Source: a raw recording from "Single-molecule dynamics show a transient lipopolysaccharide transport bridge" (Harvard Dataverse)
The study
The authors film single dye-labelled subunits (LptA, B, C, D or E) of the machine that carries LPS from the inner to the outer membrane of bacteria (inferred to be live Escherichia coli), in TIRF, which lights only the side of each cell next to the coverslip. Some recordings follow movement; slower ones measure spot lifetimes.

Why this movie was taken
It is one of many recordings comparing cells with an arabinose-inducible LptC-LptA fusion, induced or uninduced. This one is induced (concentration unknown); the strain is inferred to be LT116. Yellow to white: labelled LptB, the cytoplasmic ATPase of the inner-membrane complex (tag and dye unknown). Blue: cell bodies from one inverted phase-contrast still taken about 14 s earlier and repeated in every frame; it cannot show change and may be offset. 150 frames, 0.10 s apart, 0 to 15.2 s of a 41 s recording; no stimulus during it. Spot-rich 30.7 µm crop, 0.080 µm per pixel, smoothed, static background subtracted, fixed contrast; no bleach or drift correction. Spots may vanish by bleaching, blinking or leaving the lit zone; some may be dye on the glass. Brightness and spot counts are not comparable between movies.

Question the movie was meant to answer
How do individual LptB spots behave over time, moving or staying in place, when the LptC-LptA fusion is induced?

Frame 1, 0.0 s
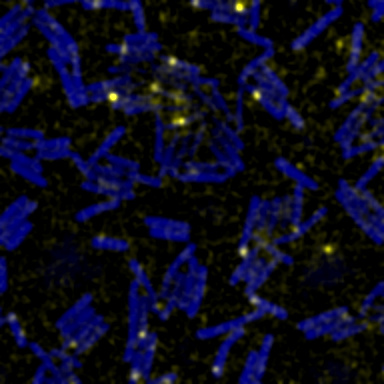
These are probably live *E. coli*, small clusters of rods in which only a few LptB molecules are visible at a time. LptB is the cytoplasmic ATPase of the Lpt machine. From other work, an LptB dimer sits beneath LptF and LptG, and ATP hydrolysis drives LPS out of the inner membrane onto LptC, then along an LptA bridge through the periplasm to LptD-LptE in the outer membrane. LptB spans no membrane itself, so its motion should report the complex it rides on: an unbridged complex can diffuse in the inner membrane, whereas one tied to the slow-moving outer-membrane translocon should stay nearly fixed. The induced LptC-LptA fusion physically links two bridge components, and the recording tests how LptB behaves when it is present.

At the start, compact LptB spots lie on or beside scattered cells, several near cell ends or edges, while most cells have none that stand out. A crowded cluster also carries a fainter, diffuse signal, which could be moving or out-of-focus molecules. The isolated spot away from any cell outline may be dye on glass, although the outlines could be offset. One frame cannot separate bridged from free complexes; persistence in place must decide.

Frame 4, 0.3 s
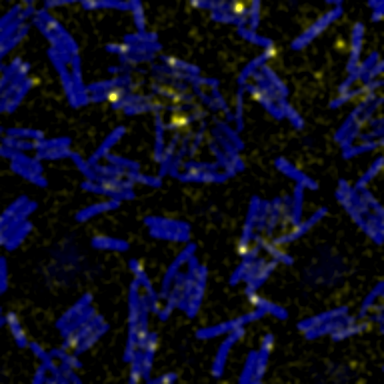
Several LptB molecules hold their positions over 0.3 s while others come and go, which suggests a slow population alongside a more mobile or blinking one. The bright spots at the edges of several cells, including the pair in the crowded cluster, shift little if at all, as expected if LptB rides on a complex bridged to the outer membrane. A freely diffusing inner-membrane complex might move only a few hundred nanometres in this time, so this is still weak evidence for tethering.

An LptB spot appears at one cell's end at about 0.2 s and brightens by 0.3 s. It could have diffused into the lit zone or slowed enough to form a sharp spot, but dye recovering from a dark state would look similar. Elsewhere, a spot at another cell end is lost, and the signal inside the crowded cluster rearranges without a traceable path. The isolated off-cell spot also vanishes, so dye loss must contribute to some disappearances.

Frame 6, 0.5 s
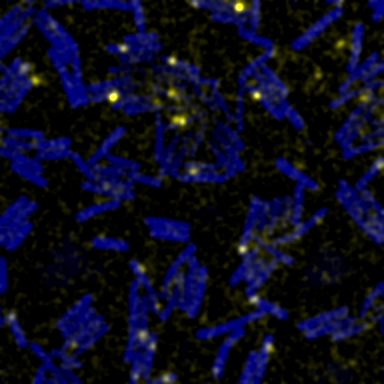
The slow LptB population persists: the brightest spots at cell edges and the pair in the crowded cluster stay within about 100 nm of their earlier positions. That extends the hint of bridge-tethered complexes to 0.5 s, but a faint spot more than a micrometre from any cell outline also stays put. If it is dye on the glass, immobility alone cannot prove tethering.

LptB signal also turns over without visible travel. A bright spot where two cells meet end to end is almost gone by 0.4 s and does not return by 0.5 s. Bleaching or blinking fits such an abrupt loss, though a complex released from its bridge could also blur away within one exposure. Nearby, an LptB spot on the edge of a small cell group sharpens in place by 0.4 s and holds, perhaps a molecule settling or its dye recovering. In the crowded cluster, scattered signal gives way to a compact spot above the pair, possibly a mobile complex slowing down, although overlapping molecules hide any path.

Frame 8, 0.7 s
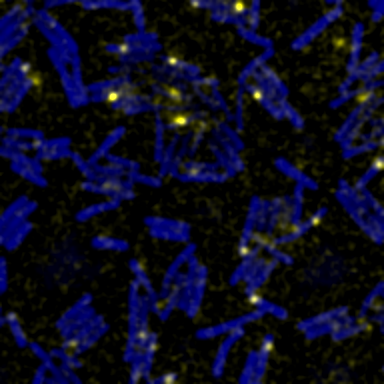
The slow LptB population still holds: the brightest cell-edge spots stay within about 100 nm of their 0.5 s positions, as expected if their complexes are bridged to the outer membrane. Fixation is still not unique to cells, since a faint spot about a micrometre from the nearest outline also persists.

Other LptB signals turn over in place. On one slender cell, a weak signal near the tip sharpens into a distinct spot by 0.7 s, shifting only a few hundred nanometres at most; this could be a diffusing complex slowing or docking, or a dye recovering. LptB at another cell's tip brightens by 0.6 s and stays bright. A spot at a third cell's end is gone by 0.6 s, with no visible exit path.

The pair in the crowded cluster looks like one elongated spot at 0.7 s. Its brighter member has gained signal and swamps the dimmer one, which is still there about half a micrometre away at much its earlier brightness, so neither complex needs to have left or approached the other. Two other spots dim at 0.6 s and partly return in place, which looks more like blinking or noise than release and rebinding.

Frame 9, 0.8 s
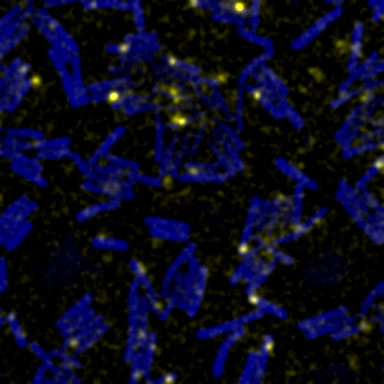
The slow LptB population is unchanged at 0.8 s: the brightest cell-edge spots and the main spot in the crowded cluster stay within about 100 nm, still consistent with complexes held by a bridge to the outer membrane. The single-cell-edge spot to the right of that cluster dims but does not move, so its change is in dye signal or noise, not release.

The LptB spot near the slender cell's tip, which sharpened at 0.7 s, has already gone. That weakens the docking idea from the last note; a brief pause by a mobile complex or a blink fits better. In the crowded cluster, the upper spot resolves into two close maxima, and a compact signal appears just beyond a cell end, within a micrometre of a weaker earlier patch. These could be mobile complexes, but one 0.1 s step cannot link them. The persistent off-cell spot fades and a faint patch appears off cells elsewhere, so weak signals of this kind are poor evidence of LptB behaviour.

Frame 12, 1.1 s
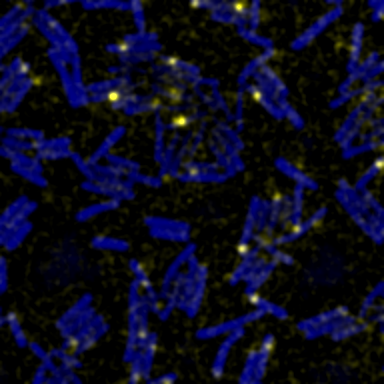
Most of the slow LptB population has now held for more than a second: the spot left of the crowded cluster, the cluster's main spot and several at cell ends stay within about 100 nm. A freely diffusing inner-membrane complex should usually have wandered farther by now; TolA, another inner-membrane protein, loses its free diffusion when a colicin bridge ties it to the outer membrane [PMC5852019]. This strengthens the case for bridge-tethered complexes, though dye stuck to glass would also stay fixed. One bright member is less rigid. LptB at the left edge of the lower cell group has shifted by about 0.2 µm since the start, either because a complex moves a little or because one of two close neighbours takes over. On a cell below the cluster, LptB dims at 0.9 s and returns in place by 1.0 s, which fits blinking or noise better than release and rebinding.

The rest turns over quickly. The compact signal beyond a cell end lasted only one frame. The two maxima in the cluster blur into a curved patch at 0.9 s, then weaken, as mobile or overlapping molecules might. LptB sharpens where two cells meet at 1.1 s, perhaps slowing there or recovering from a dark state. A steady spot beside the leftmost cell group abruptly dims without moving, so dye loss or blinking is likelier than escape.

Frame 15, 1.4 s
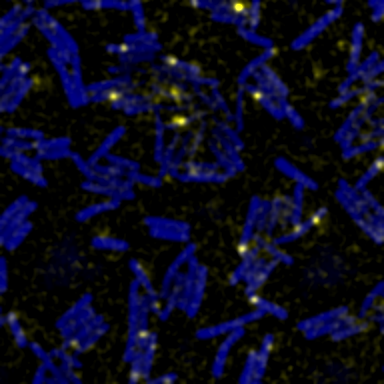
The clearest LptB behaviour is on the slender cell that touches its neighbour. The molecule that sharpened at their junction by 1.1 s holds its position, and a second spot appears about 1.7 µm along the cell at 1.2 s. Both are visible at 1.2 and 1.3 s, so this is not one complex hopping. The second stays within about 100 nm and is brightest at 1.4 s, while the first dims in place. The second spot is not at a new place: it lies within about 100 nm of the LptB that flashed near this cell's tip at 0.7 s. A return to the same point after only half a second favours a fixed complex whose dye blinks over a fresh diffusing complex arriving, although a preferred docking site is possible.

The slow population persists. The LptB spot left of the crowded cluster dims without moving, probably through dye loss or blinking. The cluster's main spot is still elongated, so its second lobe reflects a neighbouring molecule rather than travel. Above it, LptB signal spreads into an arc at 1.3 s and is compact again at 1.4 s, as mobile or overlapping molecules might produce. A spot clear of any cell appears at 1.3 s and largely fades by 1.4 s, so brief isolated flashes remain unreliable.

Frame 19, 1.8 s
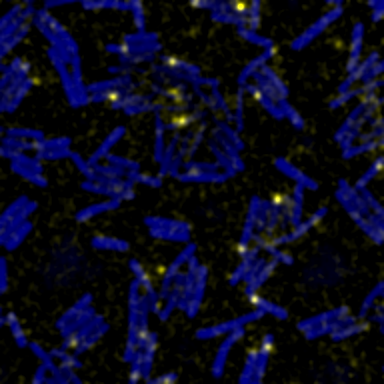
LptB returns to the end of a cell in the group above the slender cell. A weaker spot stood within about 150 nm of this point at 1.0 to 1.3 s and was lost into diffuse signal at 1.4 and 1.5 s; a spot forms again at 1.6 s, brightens by 1.7 s, and stays within about 150 nm through 1.8 s. Reappearance at nearly the same point suggests a fixed complex with a blinking dye, or a site where mobile complexes repeatedly slow or become bridged. The diffuse signal nearby persists and no path joins it to the spot, so these remain unseparated.

On the slender cell, both LptB spots are lost. The second stays bright to 1.5 s, then fades in place to little by 1.8 s. Such a brief stay could be transient capture, but it could equally be dye loss, so it gives little support for stable bridging.

The slow population otherwise persists. The LptB spot at the cell corner below the returning one dims without moving, as does one right of the crowded cluster, so bleaching or blinking is likelier than release. Off-cell flashes continue.

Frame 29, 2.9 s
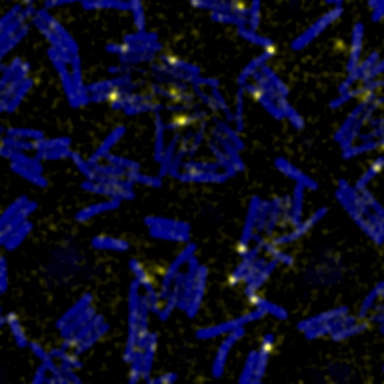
The LptB molecule that seemed to settle at a cell end in the group above the slender cell does not stay. Its spot is gone by 2.0 s, returns weakly within about 0.25 µm at 2.3 and 2.7 s, and is lost again by 2.9 s. That weakens the idea of stable bridging there; a blinking dye, or mobile complexes revisiting the site, fits better.

The slow population, by contrast, holds through 2.9 s. LptB at the cell corner below recovers its brightness in place, which argues against bleaching as the cause of its earlier dimming. The spot left of the crowded cluster also dims at 2.3 s and is bright again at 2.7 s without moving. Both fit complexes held by a bridge, with intermittent dye signal.

LptB appears abruptly at another cell end at 2.9 s, and a weak spot at a cell tip right of the cluster brightens intermittently. Neither shows an approach path, so capture cannot be separated from dye recovery. Steady off-cell spots still limit the argument.

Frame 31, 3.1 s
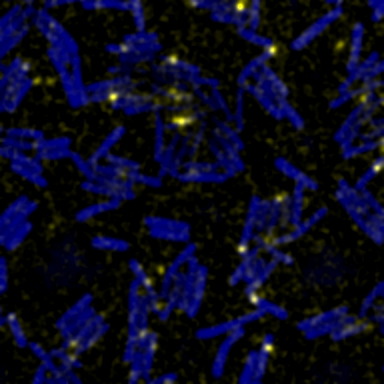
Two LptB signals at cell edges are lost without visible travel, while the slow population persists. The spot on the edge of the cell group right of the crowded cluster is bright at 2.9 s and gone at 3.0 s. Another, at a cell end in the lower group, dims in place at 3.0 s and is gone by 3.1 s; its dye may have switched off partway through that exposure. Such in-place losses fit bleaching or blinking best, but a complex released from its bridge and diffusing fast enough to blur cannot be excluded.

LptB also appears as a loose patch at a cell end at the top of the nearby group at 3.0 s, then sharpens within about 0.2 µm by 3.1 s. This could be a mobile complex slowing; two frames cannot show bridging. Neighbouring bright cell-end spots stay within about 100 nm, still consistent with tethering. Two faint off-cell spots are again a caution against reading too much into weak signals.

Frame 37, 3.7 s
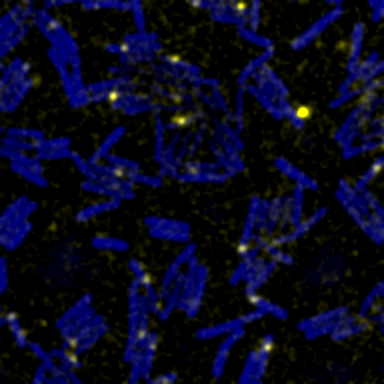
The newly sharpened LptB molecule at the cell end atop the lower group stays only briefly. It holds its place and is brightest at 3.4 s, then fades without moving and is lost by 3.7 s. A short-lived association is possible, but bleaching or blinking explains it equally well. LptB at the cell end right of the crowded cluster also dims sharply by 3.2 s, flickers weakly in place and is gone by 3.7 s, which again favours dye loss over escape.

The slow population persists: the cluster's main spot, the one to its left and several at cell ends stay within about 100 nm, still consistent with bridge-tethered complexes.

At 3.7 s an exceptionally bright signal appears just outside a cell near its tip, with no precursor there. It far outshines the other spots, so a dye aggregate or labelled debris reaching the glass is likelier than one LptB complex docking. A longtime off-cell spot also disappears.

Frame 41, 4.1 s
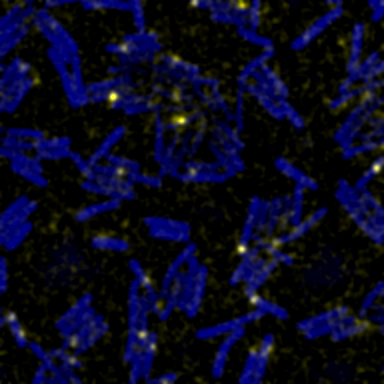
The long-lived LptB population still holds its positions. The cluster's main spot, the one to its left and those at several cell ends stay within about 100 nm to 4.1 s, consistent with complexes tied to the outer membrane through a bridge. A weaker LptB spot at the lower edge of the cluster also sharpens in place from 3.9 s, and the main spot's second lobe brightens and fades without the spot moving.

The very bright signal beside the cell tip is almost gone by 3.8 s and absent from 3.9 s. This corrects my earlier suggestion: if an aggregate or debris reached the glass, it did not stick. A particle passing briefly through the lit zone, or a detector artefact, fits better than LptB capture and release.

LptB at a cell end in the lower part of the field stays bright to 3.9 s, then dims sharply in place by 4.0 s. Dye loss is likelier than unbridging, although rapid escape cannot be excluded.

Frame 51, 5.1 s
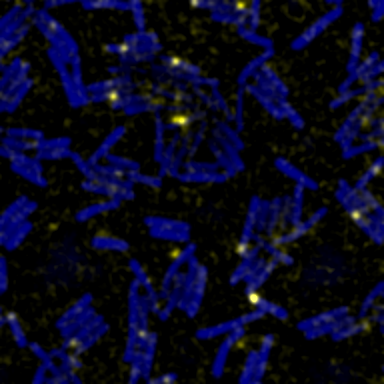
The long-lived LptB population mostly keeps its positions to 5.1 s, and one member gains signal. Where two cells meet at the foot of the lower group, the spot brightens abruptly from about 4.9 s to roughly 1.7 times its earlier brightness at 5.1 s, and its centre shifts by almost 100 nm. Each Lpt complex carries two LptB subunits, but a second dye in the same complex, only nanometres away, should not move the centre. A close neighbour switching on or arriving, probably some 0.2 to 0.3 µm away, fits better.

LptB at the crowded cluster's upper edge is also less rigid than it looked: it jumps about 0.2 µm at 4.2 s as it brightens, then holds its new place. One molecule taking over from a neighbour would do this, as would a short step by a loosely held complex.

Elsewhere, LptB on a slender cell fades in place and is nearly gone by 4.9 s, and the weaker spot of a nearby pair is lost by about 4.4 s. Neither visibly travels, so dye loss remains likelier than unbridging. A new spot beside a cell tip sharpens from 4.6 s and holds, but lies outside the outline and may be on glass. Another, on a right-hand cell group, is clear only at 5.1 s, too late to judge capture.

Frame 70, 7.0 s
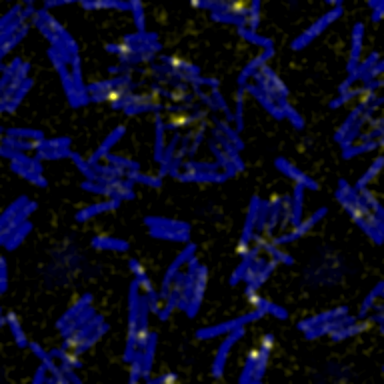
The long-lived LptB population outlasts another 1.9 s with little displacement: the crowded cluster's main spot, the one to its left and several at cell ends stay within about 100 nm, still consistent with complexes bridged to the outer membrane. LptB on the edge of the right-hand cell group is an exception. At steady brightness it shifts about 0.4 µm along the group between 5.7 and 6.3 s, steps part of the way back at 6.6 s, then dims by 7.0 s. Confined movement of one complex would do this, as would two neighbours alternating.

At the foot of the lower group, LptB loses its extra signal: it dips from 5.8 to 6.1 s, recovers by 6.2 s and dims again from 6.7 s. A neighbouring dye blinking or bleaching fits better than a complex leaving.

LptB sharpens at a cell tip near the bottom from 6.4 s, and a second spot about 1.3 µm away is bright by 7.0 s. Both are visible together, so this is not one complex hopping. On a slender cell, LptB signal lies along the axis at 7.0 s, perhaps a mobile complex or two neighbours.

The spot beside a cell tip is gone by about 5.2 s, so it was not lasting evidence of fixation. Another, about half a micrometre clear of any outline near the bottom cells, sits fixed from 5.1 to 6.1 s and then vanishes in one step, so a fixed spot that switches off need not be LptB in a cell.

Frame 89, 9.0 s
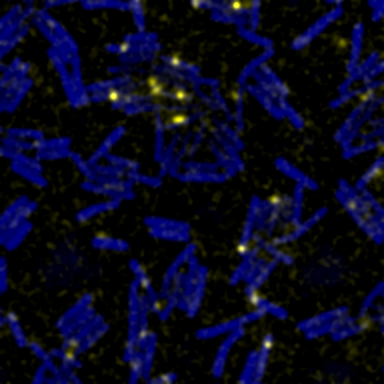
The long-lived LptB population has now lasted 9 s with little displacement, still consistent with complexes tied to the outer membrane through a bridge. The spot left of the crowded cluster and several at cell ends stay fixed; one dims at 7.3 s and recovers in place by 7.7 s, so its complex probably never left. The cluster's main spot changes its lobes without travelling, as neighbouring blinking molecules would.

LptB is again present at the cell end atop the lower group, a few hundred nanometres from where it flickered in the first seconds. This time it holds for about 2 s within about 150 nm, so the stay could be a bridged complex, though a recovered dye in a fixed complex would look the same.

A new LptB spot forms inside the cluster, where only a weak patch lay at 7.0 s. It sharpens at 8.0 s, is bright by 8.4 s and stays within about 150 nm to 9.0 s. A mobile complex may have become bridged there, but dye recovery in a fixed complex also fits. Two more maxima emerge nearby by 9.0 s, too recently to judge.

In the lower pair, the second LptB is gone by 7.3 s while its tip neighbour remains. On the slender cell, one of the two axial signals stays in place, favouring two neighbours over one moving complex.

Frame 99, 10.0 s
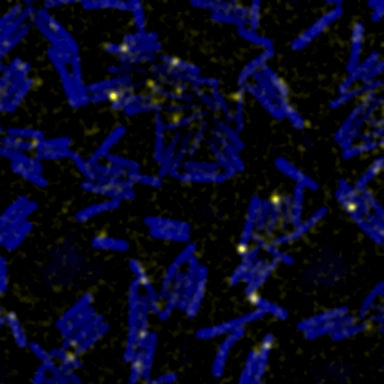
Several long-lasting LptB signals are lost in this second, all without visible travel. At the top of the field, the bright spot on a cell group and a second one about 3.3 µm away, both present since the start, go dark within about 0.2 s of each other by 9.4 s. Independent bleaching is likely, but losses so close together in one group could also mean that its cells moved slightly out of the lit zone.

In the crowded cluster, the brighter member of the main pair drops from 9.1 s and is gone by 9.6 s. The weaker member, about half a micrometre away, keeps its brightness, so the apparent shift of the main spot is a change of molecule and not movement. The central spot, apparently the one that formed by 8.4 s, strengthens from 9.2 to 9.5 s, then drops sharply by 9.7 s, leaving a weak remnant within about 0.35 µm. An extra dye switching on, followed by bleaching or blinking, fits this rise and fall. Release into fast diffusion remains possible, so neither spot's end can be read as the end of a bridge. Of the two maxima new at 9.0 s, only one clearly remains.

Elsewhere, slow LptB persists: the spots left of the cluster and at several cell ends in the lower group stay within about 100 nm, still consistent with bridge-tethered complexes. On the right-hand cell group, LptB brightens at 9.2 s, dips at 9.5 s and recovers in place by 9.7 s, which favours blinking over unbridging and rebinding.

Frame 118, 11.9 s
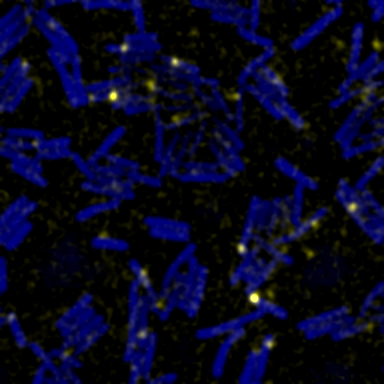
The long-lived LptB at the foot of the lower group gains signal again without moving: it is moderate at 10.3 s, jumps by 10.6 s and stays bright to 11.9 s. Its centre now shifts by only about 20 nm, much less than in the earlier bright spell, so the extra dye this time lies close to the lasting one. The second LptB of the same complex is therefore possible, as is a very near neighbour; a new arrival is not excluded. A dimmer companion appears about 1.3 µm away at 10.3 s, while the main spot stays, so it did not split off by travel; it lies off the outline and may be on glass.

LptB atop the same group is bright at 10.0 s, fades in place and is gone by about 11.0 s, probably through dye loss. At the group's left edge it dims by 10.3 s but holds position, consistent with tethering.

Near the tip of a slender cell, LptB appears at 11.2 s and stays while weakening, within about a quarter of a micrometre of where it flashed in the first two seconds. That fits a complex fixed there whose dye is often dark, or repeated brief capture. The second spot beside the bottom tip, which had returned near its earlier place at 10.0 s, is gone by 11.3 s, again without a visible exit path.

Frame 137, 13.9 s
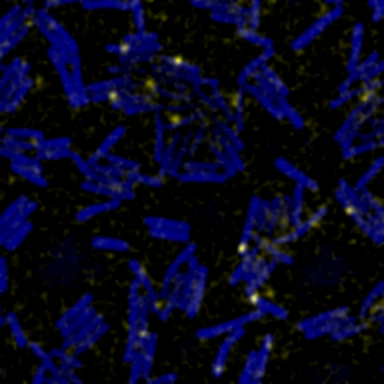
The long-lived LptB population still contains fixed members, and two of its brightest spots lose signal in place. At the foot of the lower group, LptB stays bright to 13.3 s, drops by 13.6 s and leaves a dimmer spot at the same site. Left of the crowded cluster, LptB falls by 12.9 s and its remnant also persists. One dye going dark while another keeps shining, in one complex or close neighbours, fits better than unbridging. LptB at the lower group's left edge stays fixed throughout.

Two other sites are less rigid. LptB on the right-hand cell group creeps about 0.3 µm between 12.1 and 13.3 s while its brightness holds, and only then dims. A gradual shift at steady brightness looks more like slow or confined movement of one complex than an abrupt change of neighbour, though a slow exchange of signal between two would blur the same way. The cluster's upper-edge spot shifts about 0.25 µm around a dip at 13.3 s, where one neighbour replacing another is likelier.

At a cell end near the top, LptB appears by 12.2 s, holds position to 13.6 s with brief dips and is almost gone by 13.9 s, so brief capture and dye switching remain indistinguishable.

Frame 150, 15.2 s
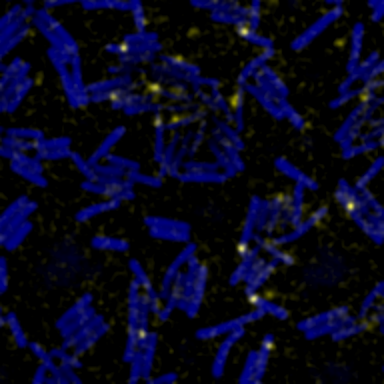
The long-lived LptB population still includes fixed complexes at the end of the sequence. At the foot and left edge of the lower group, LptB stays within about 100 nm despite brightness changes, still consistent with bridging to the outer membrane. At the cell end near the top that went dark at 13.9 s, LptB is back in exactly the same place by 14.2 s, bright at 14.5 s, nearly lost at 14.8 s and back again by 15.0 s. Repeated returns within about 100 nm favour dye blinking in one fixed complex over release and rebinding.

Other sites are looser. On the right-hand cell group, LptB dims, brightens and shifts about 0.3 µm within about 0.3 s after 14.5 s, then holds. The central cluster signal spreads and re-forms about 0.4 µm away by 15.0 s. Confined movement or alternating neighbours could explain either. A bright cell-end flash at 14.3 s is gone by 14.5 s; it lies where LptB also flashed at 2.9 s, so this too may be a fixed complex with a mostly dark dye. LptB at a slender cell's tip is lost by 15.2 s, again without visible travel.

Overall, the movie shows persistent, nearly fixed LptB among short-lived signals. Without an uninduced comparison, it cannot show that the LptC-LptA fusion causes this behaviour.

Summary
In the Lpt machine, LptB hydrolyses ATP beneath LptFG to drive LPS along LptC and LptA to the outer membrane. LptB should therefore diffuse when its complex is unbridged and stay nearly still when the bridge ties it to the slow outer-membrane translocon.

From 0 to 15.2 s, a minority of LptB sites stayed nearly fixed. One at a cell end in the upper left and one in the lower-left group held their place to within about 100 nm throughout; the foot and left edge of the lower group stayed within about 0.2 µm, most of the left edge's shift coming in the first 1 to 2 s. The spot left of the crowded cluster lasted throughout, dipping at 2.3 s and dimming in place at about 12.8 s. Other long-lived spots ended abruptly in place: two at the top of the field by 9.4 s, and the brighter member of the cluster's main pair between 9.1 and 9.6 s. Many signals lasted 0.1 s to a few seconds and vanished without visible travel, and several came back at the same place, as on a slender cell (0.7 and 1.2–1.8 s) and at a top cell end (12.1–15.2 s). A few shifted 0.2–0.4 µm, including the right-hand group (5.7–6.6, 12.1–13.3 and 14.5–14.8 s) and the cluster's upper edge (4.2 and 13.3 s).

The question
Partly. With the fusion induced, the traceable LptB spots mostly stay in place, as expected of bridge-tethered complexes; in other work, an inner-membrane protein stops diffusing freely when a bridge ties it to the outer membrane [PMC5852019]. Short-lived spots that return to the same point look more like blinking dyes in fixed complexes than like arrivals. No LptB was followed along a clear, long diffusive path here, so a mobile fraction is possible but not shown; fast molecules may blur away.

Comparison with uninduced recordings points the same way but weakly. Among spots followed for at least six frames, 6 of 95 moved measurably here (apparent diffusion above 0.02 µm²/s), against 13 of 77 in one uninduced field of probably the same strain; in the other strain it was 16 of 152 in two induced fields and 36 of 111 in one uninduced field. Fixed LptB was plentiful without induction too, and some uninduced spots visibly wandered by more than half a micrometre. With so few fields and repeated counts of the same sites, this suggests but does not establish that the fusion holds LptB in place.

Immobility does not prove bridging, because spots 0.3 to 1 µm clear of cells also stayed fixed for seconds, one beside the upper-right cells recurring from 0.0 to 15.2 s. Dye loss prevents disappearances being read as bridge lifetimes.

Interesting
1. Several lasting LptB sites lie at cell ends or junctions (lower group, 0.0–15.2 s). Complexes might be held longer there, perhaps because polar outer membrane turns over slowly; little new outer-membrane protein is inserted at old poles [PMC9242858]. Low confidence: curvature, illumination and outline offset could mislead. Mapping spot lifetimes against simultaneous membrane outlines would test it.

2. LptB at the lower group's foot brightens about 1.7-fold twice. The first time (4.9–6.7 s) its centre shifts by almost 100 nm, which suggests a close neighbour; the second time (10.3–13.3 s) it shifts only about 20 nm, which allows the second LptB of one complex. Moderate confidence that dye switching contributes, low confidence in the assignment. Step-size analysis, with fixed cells and a different dye, could separate blinking from subunit exchange.

3. Some persistent LptB signals shift 0.2–0.4 µm, notably on the right-hand group, where one shift was gradual at steady brightness (12.1–13.3 s), while other sites moved less than 0.1 µm, which argues against stage drift. Loosely confined complexes or alternating neighbours could explain this. Low confidence. Sparser labelling, or two-colour imaging of LptB with LptD, would show whether they move together.

